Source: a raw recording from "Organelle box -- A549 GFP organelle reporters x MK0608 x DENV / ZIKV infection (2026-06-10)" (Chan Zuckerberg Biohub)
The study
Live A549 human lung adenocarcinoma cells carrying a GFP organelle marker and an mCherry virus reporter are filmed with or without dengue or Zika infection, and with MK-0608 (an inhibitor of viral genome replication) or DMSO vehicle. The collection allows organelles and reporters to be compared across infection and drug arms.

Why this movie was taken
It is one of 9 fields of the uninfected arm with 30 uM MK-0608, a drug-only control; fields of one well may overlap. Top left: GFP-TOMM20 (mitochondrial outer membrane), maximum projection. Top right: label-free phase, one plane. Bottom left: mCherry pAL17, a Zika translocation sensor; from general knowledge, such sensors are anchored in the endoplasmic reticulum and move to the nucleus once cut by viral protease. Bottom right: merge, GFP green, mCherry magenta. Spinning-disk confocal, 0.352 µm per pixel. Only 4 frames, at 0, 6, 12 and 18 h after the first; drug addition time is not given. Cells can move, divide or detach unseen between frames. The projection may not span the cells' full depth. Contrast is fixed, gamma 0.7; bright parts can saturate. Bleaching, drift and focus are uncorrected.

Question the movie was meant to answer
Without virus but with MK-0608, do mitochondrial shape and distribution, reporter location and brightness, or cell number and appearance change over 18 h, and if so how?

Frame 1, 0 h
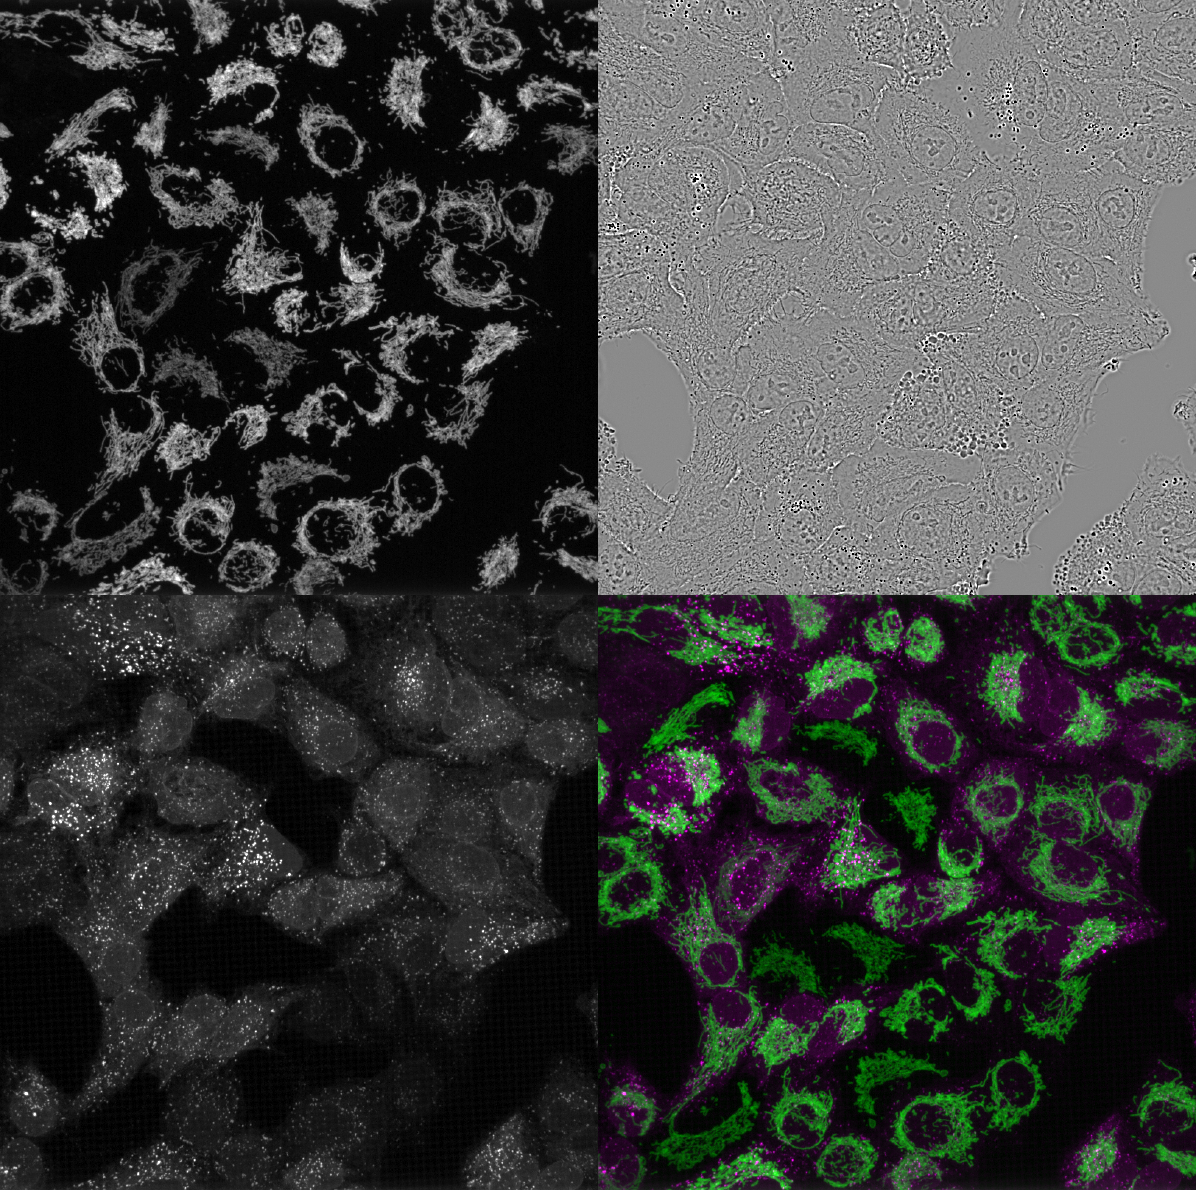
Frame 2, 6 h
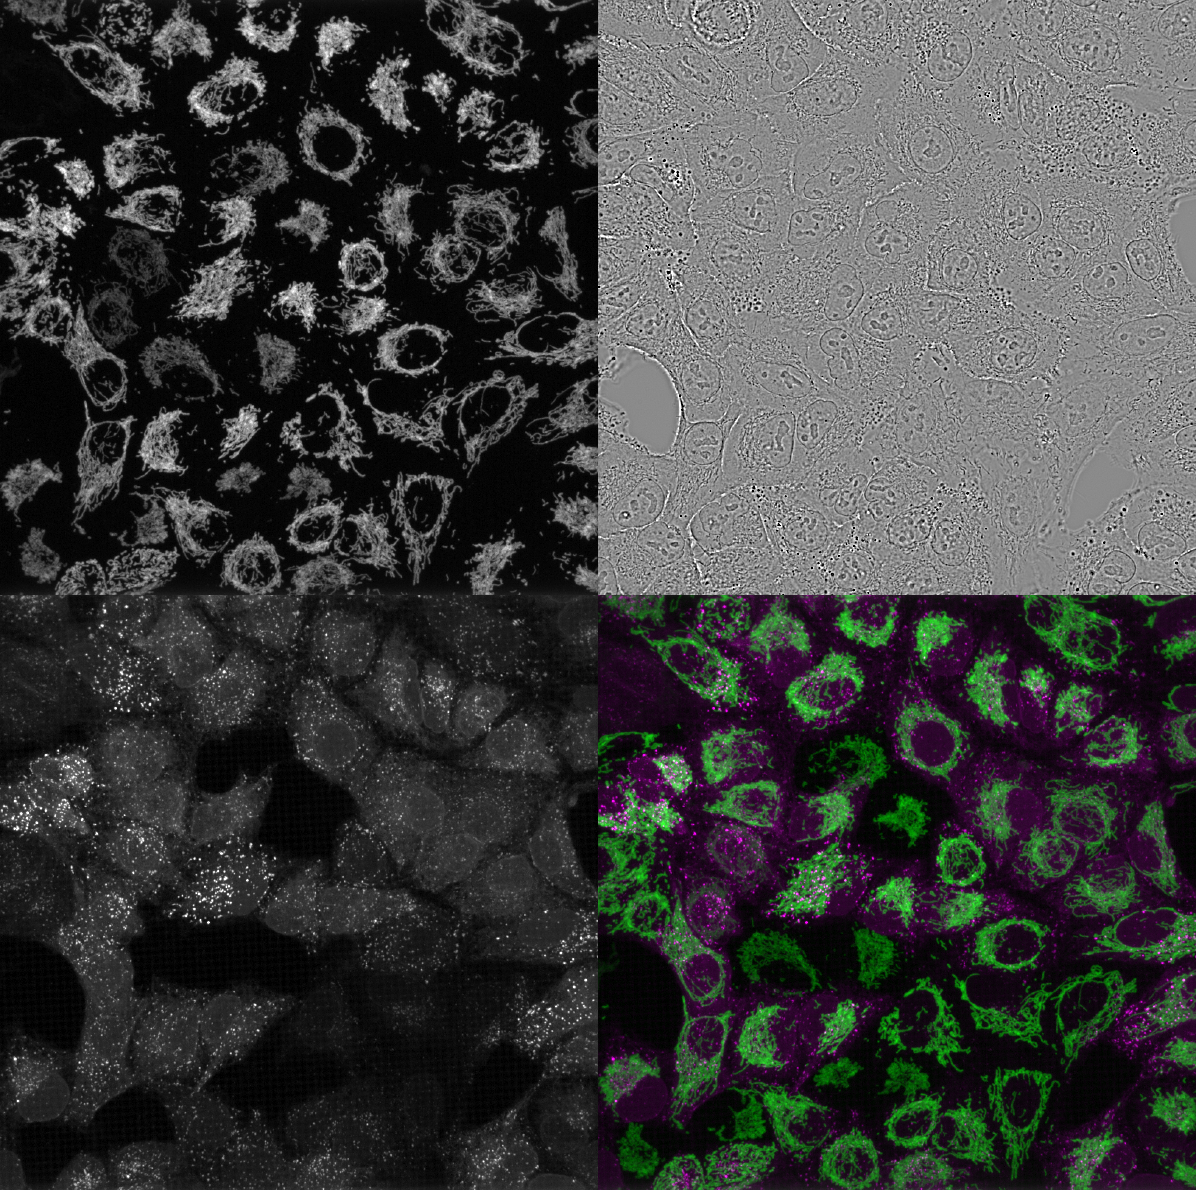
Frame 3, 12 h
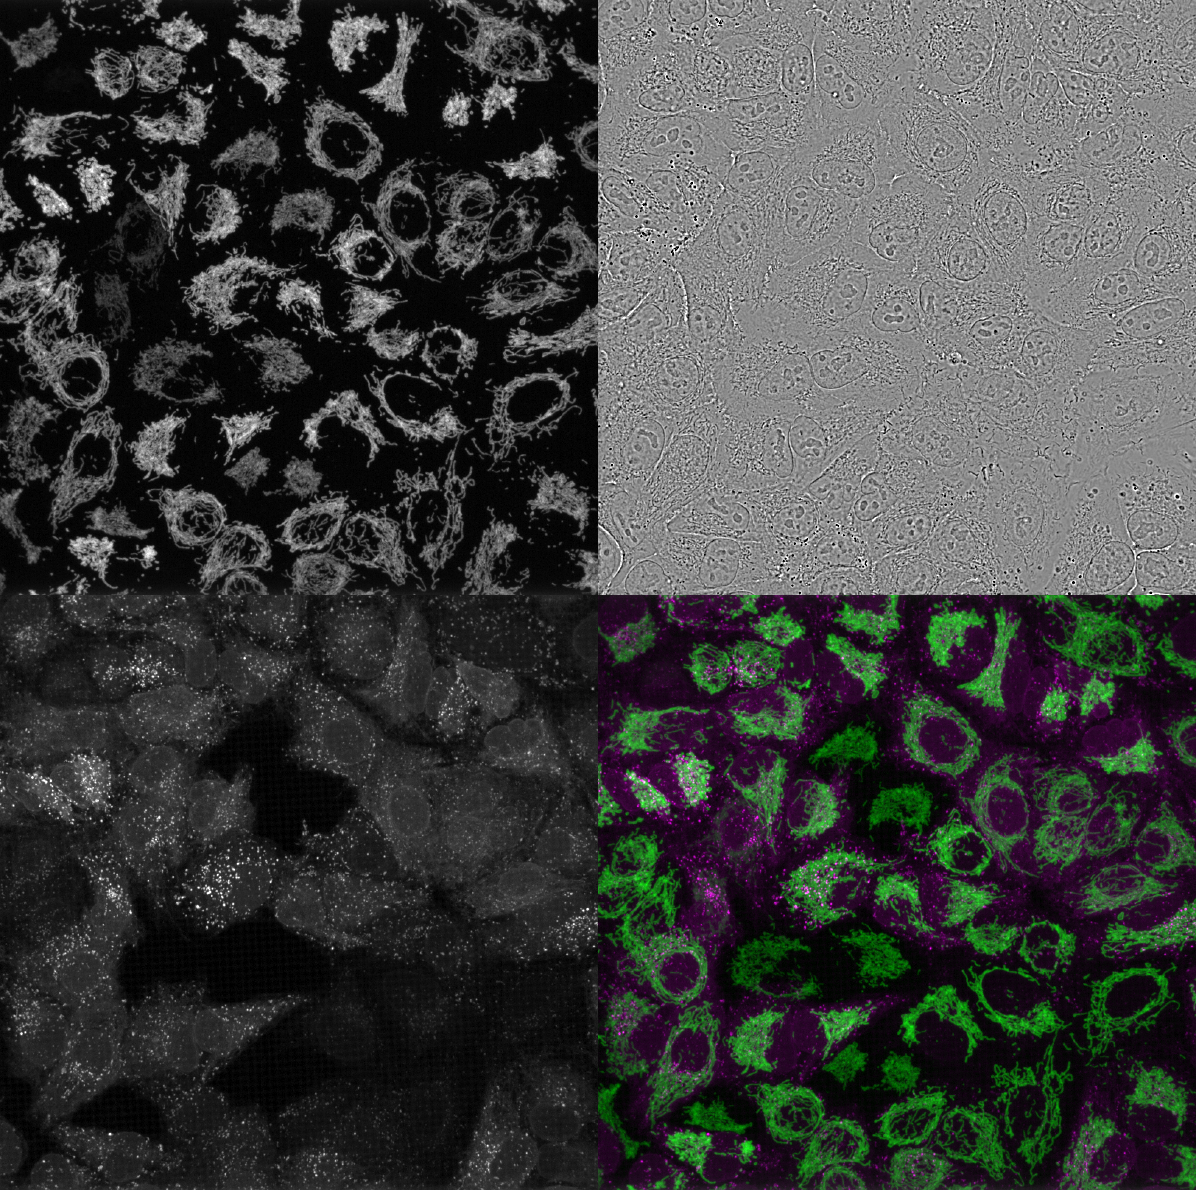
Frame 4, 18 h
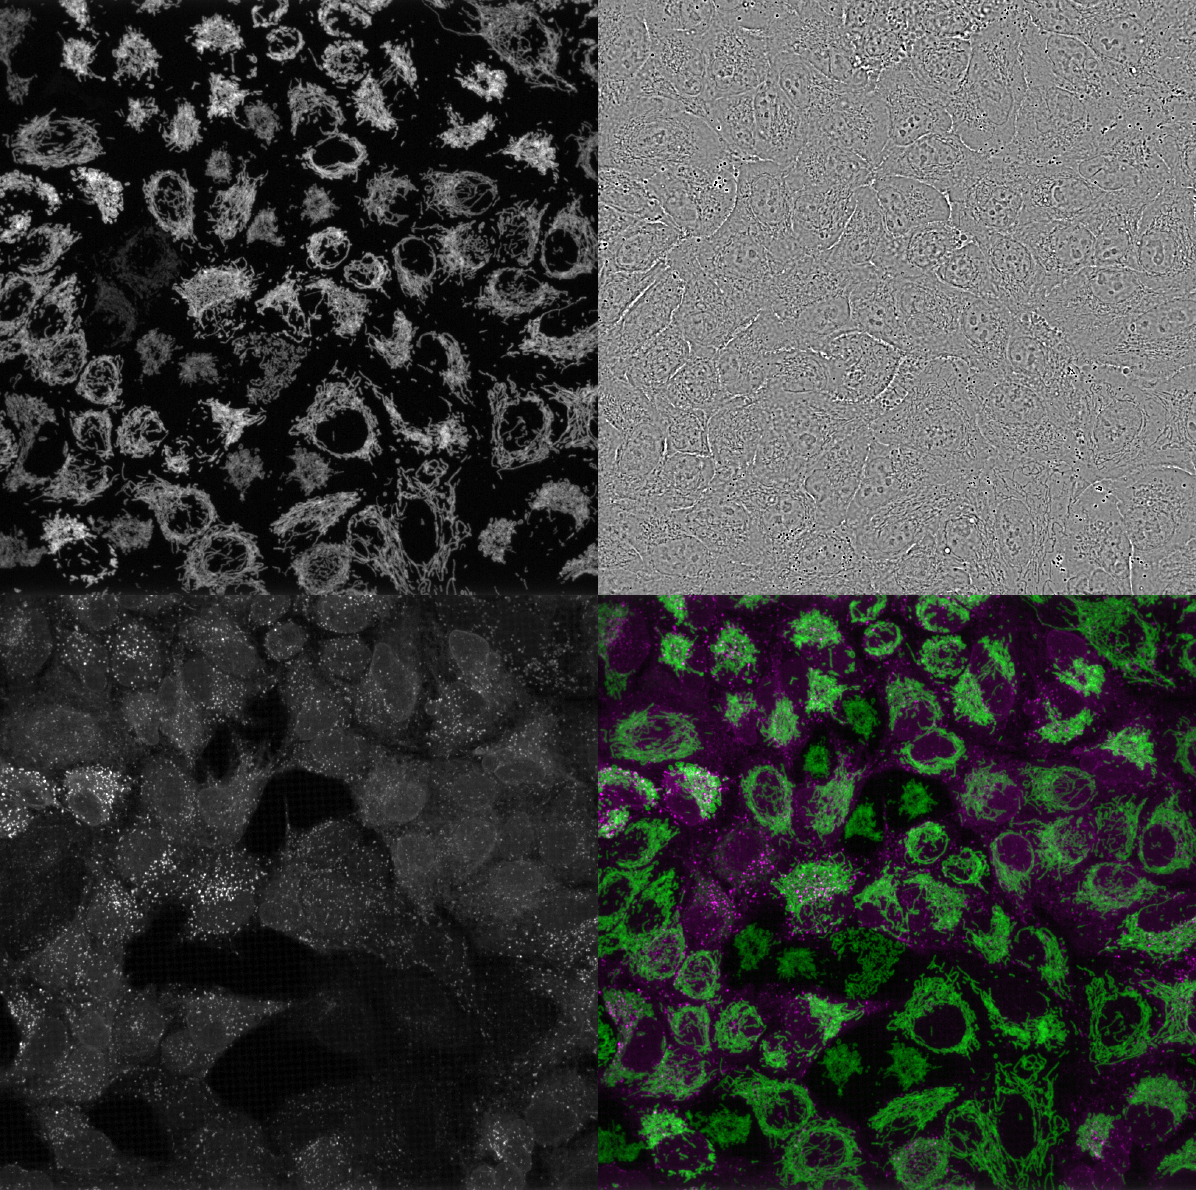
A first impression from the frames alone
Cells low in both reporters share a compact, star-like mitochondrial layout that apparent daughters keep. Seen: the cells in pAL17-dark patches are also among the dimmest for GFP-TOMM20. Many, especially by 12-18 h, gather mitochondria into a small radiating cluster rather than a ring around the nucleus. A lower dim pair that appears at 6 h, apparently from one dim cell, keeps this matched layout to 18 h. Established: reporter silencing or low copy number passes to daughters, and sister cells can resemble each other. Inference: organelle layout may be a clonal state linked to low reporter load, or TOMM20 and ER-sensor expression may themselves push networks toward rings. Earlier notes treated compaction as crowding and recent division. The lower pair staying compact for 12 h suggests that recent division alone is not enough. Caveat: dim signal can hide fine peripheral tubules, and some low cells held broader crescents at 0 h.

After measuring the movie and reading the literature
Reporter-poor cells need not have compact mitochondria
In this field the cells lacking the red reporter and faint for the green one keep their mitochondria to one side of the nucleus, but some equally faint red-negative cells in four other fields have ordinary rings, so low reporter level alone does not set the layout; whether this small group inherits it is untested.

What could not be tested comes first. No independent mitochondrial stain, clonal label or whole-cell outline exists here, and ordinary sister pairs were not tracked as a control. So cause and kinship are open; only the association can be judged.

The first reader saw something real, but local. Dark patches in the red reporter hold cells that are also faint for GFP-TOMM20 (0.181 against 0.297). None forms a closed ring: 0 of 25 cell-frames, against 24 of 120 among red-positive cells. These are about six lineages seen repeatedly, and at 0 h the contrast, 0 of 6 against 7 of 25, is within chance.

In time, the stars arrive late. At 0 h none of the six is compact; at 18 h 8 of 11 are, more than the 11 of 34 among neighbours. Six of those eight belong to three matched pairs that appear between 12 and 18 h, apparently by division. One undivided cell broadens. The lower pair is the exception: compact from 6 to 18 h, so very recent division cannot explain it, but it is one pair.

Low reporter level is not enough to give this layout. In five other uninfected movies the hole test called 8 of 17 double-low objects rings; checking each outline leaves 7, from about five distinct cells or groups in four fields. Faint red-positive cells in the main field also have more rings than bright ones, 13 of 36 against 0 of 11, against the idea that reporters push networks toward rings.

Evidence the other way must be weighed. My earlier figure of no compact double-low cells elsewhere depended on merged outlines and a strict cutoff; a looser cutoff gives 4 of 17, against 13 of 25 here. In one field of the same well, double-low cells look ring-like or broad at 6 h and mostly clustered by 12-18 h. That partly echoes the finding, though it also suggests that the layout changes within hours.

Could processing have produced it? The maximum projection can hide a ring in depth or miss peripheral tubules, and the lower pair's area depends on threshold. Yet equally dim cells show whole rings, and phase suggests nuclei beside the clusters, so this is unlikely to be the whole cause.

The simplest reading is a few perhaps related cells with lost or silenced red reporter, holding mitochondria to one side and then dividing. Contraction and re-spreading of mitochondria around division is known (PMC4538849, PMC8301041). The record has no paper and does not report this. A group with an inherited layout is possible, not shown.

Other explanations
1) Inherited layout state in a local clone, whatever its reporter level. For: 0/25 rings, matched pairs, E compact 12 h, partial echo in 04_001002 of the same well. Against: about six lineages, kinship unproven, C broadens, D nearly closes a ring, and in 04_001002 the layout appears to switch from ring-like to clustered between 6 and 12 h (by eye). About 12%.
2) Reporter load drives rings. Against: double-low rings elsewhere; faint positive cells have more rings. About 3%.
3) Dim signal, threshold or projection. For: E2 grows from 127 to 255 um2 when the threshold drops from 45 to 30, and both reach 245-314 um2 at 14-20, probably by joining neighbours, which was not separated. Against: equally dim cells show whole rings and phase suggests lateral nuclei. About 4% as main cause.
4) Drug: no untreated field shows the link, but only two were opened, and three of four treated fields do not show it as a whole. About 1%.

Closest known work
Nearest, PMC4538849 (passages opened): Miro/Cenp-F spread mitochondria in daughters of human cells; without them mitochondria stay clumped near the nucleus, in G1 and S/G2. Same: post-division spreading, scored by moment of inertia. Differs: gene loss, no reporter level, no sister matching. Left as new: only the unproven like layout of a few reporter-dark sisters.
PMC8301041 (passages opened): mitochondrial mass contracts to a small volume from metaphase to telophase and is then distributed to daughters (Tom20, Vero). Differs: studies abundance gradients.
PMC9640912 (passages opened): dual ER reporter for dengue; mitochondria only a future extension.
Abstracts only: PMC6039982 (A549 pedigree correlations, no organelles); PMC6418128 (sister-cell transcription correlates); PMC7392891 (transgene silencing or copy loss).

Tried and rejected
First watershed split rings; replaced by merging, with hand regions for the main mCherry-negative cells. Merging still joins touching cells, which inflates Rg and made one false ring. Angular-coverage ring score was insensitive; replaced by enclosed holes. The p=0.0007 ring contrast between movies is dropped: repeated cells, and its 12/35 includes merged objects and a false ring. Partial correlations were inconsistent. NOT RUN: independent mitochondrial stain, clonal label, whole-cell area control (cell edges not segmentable), blind scoring, and tracking of mCherry-positive sister pairs as a control for pair E. Saturation is about 0.01% of GFP pixels; no spliced or repeated frames.

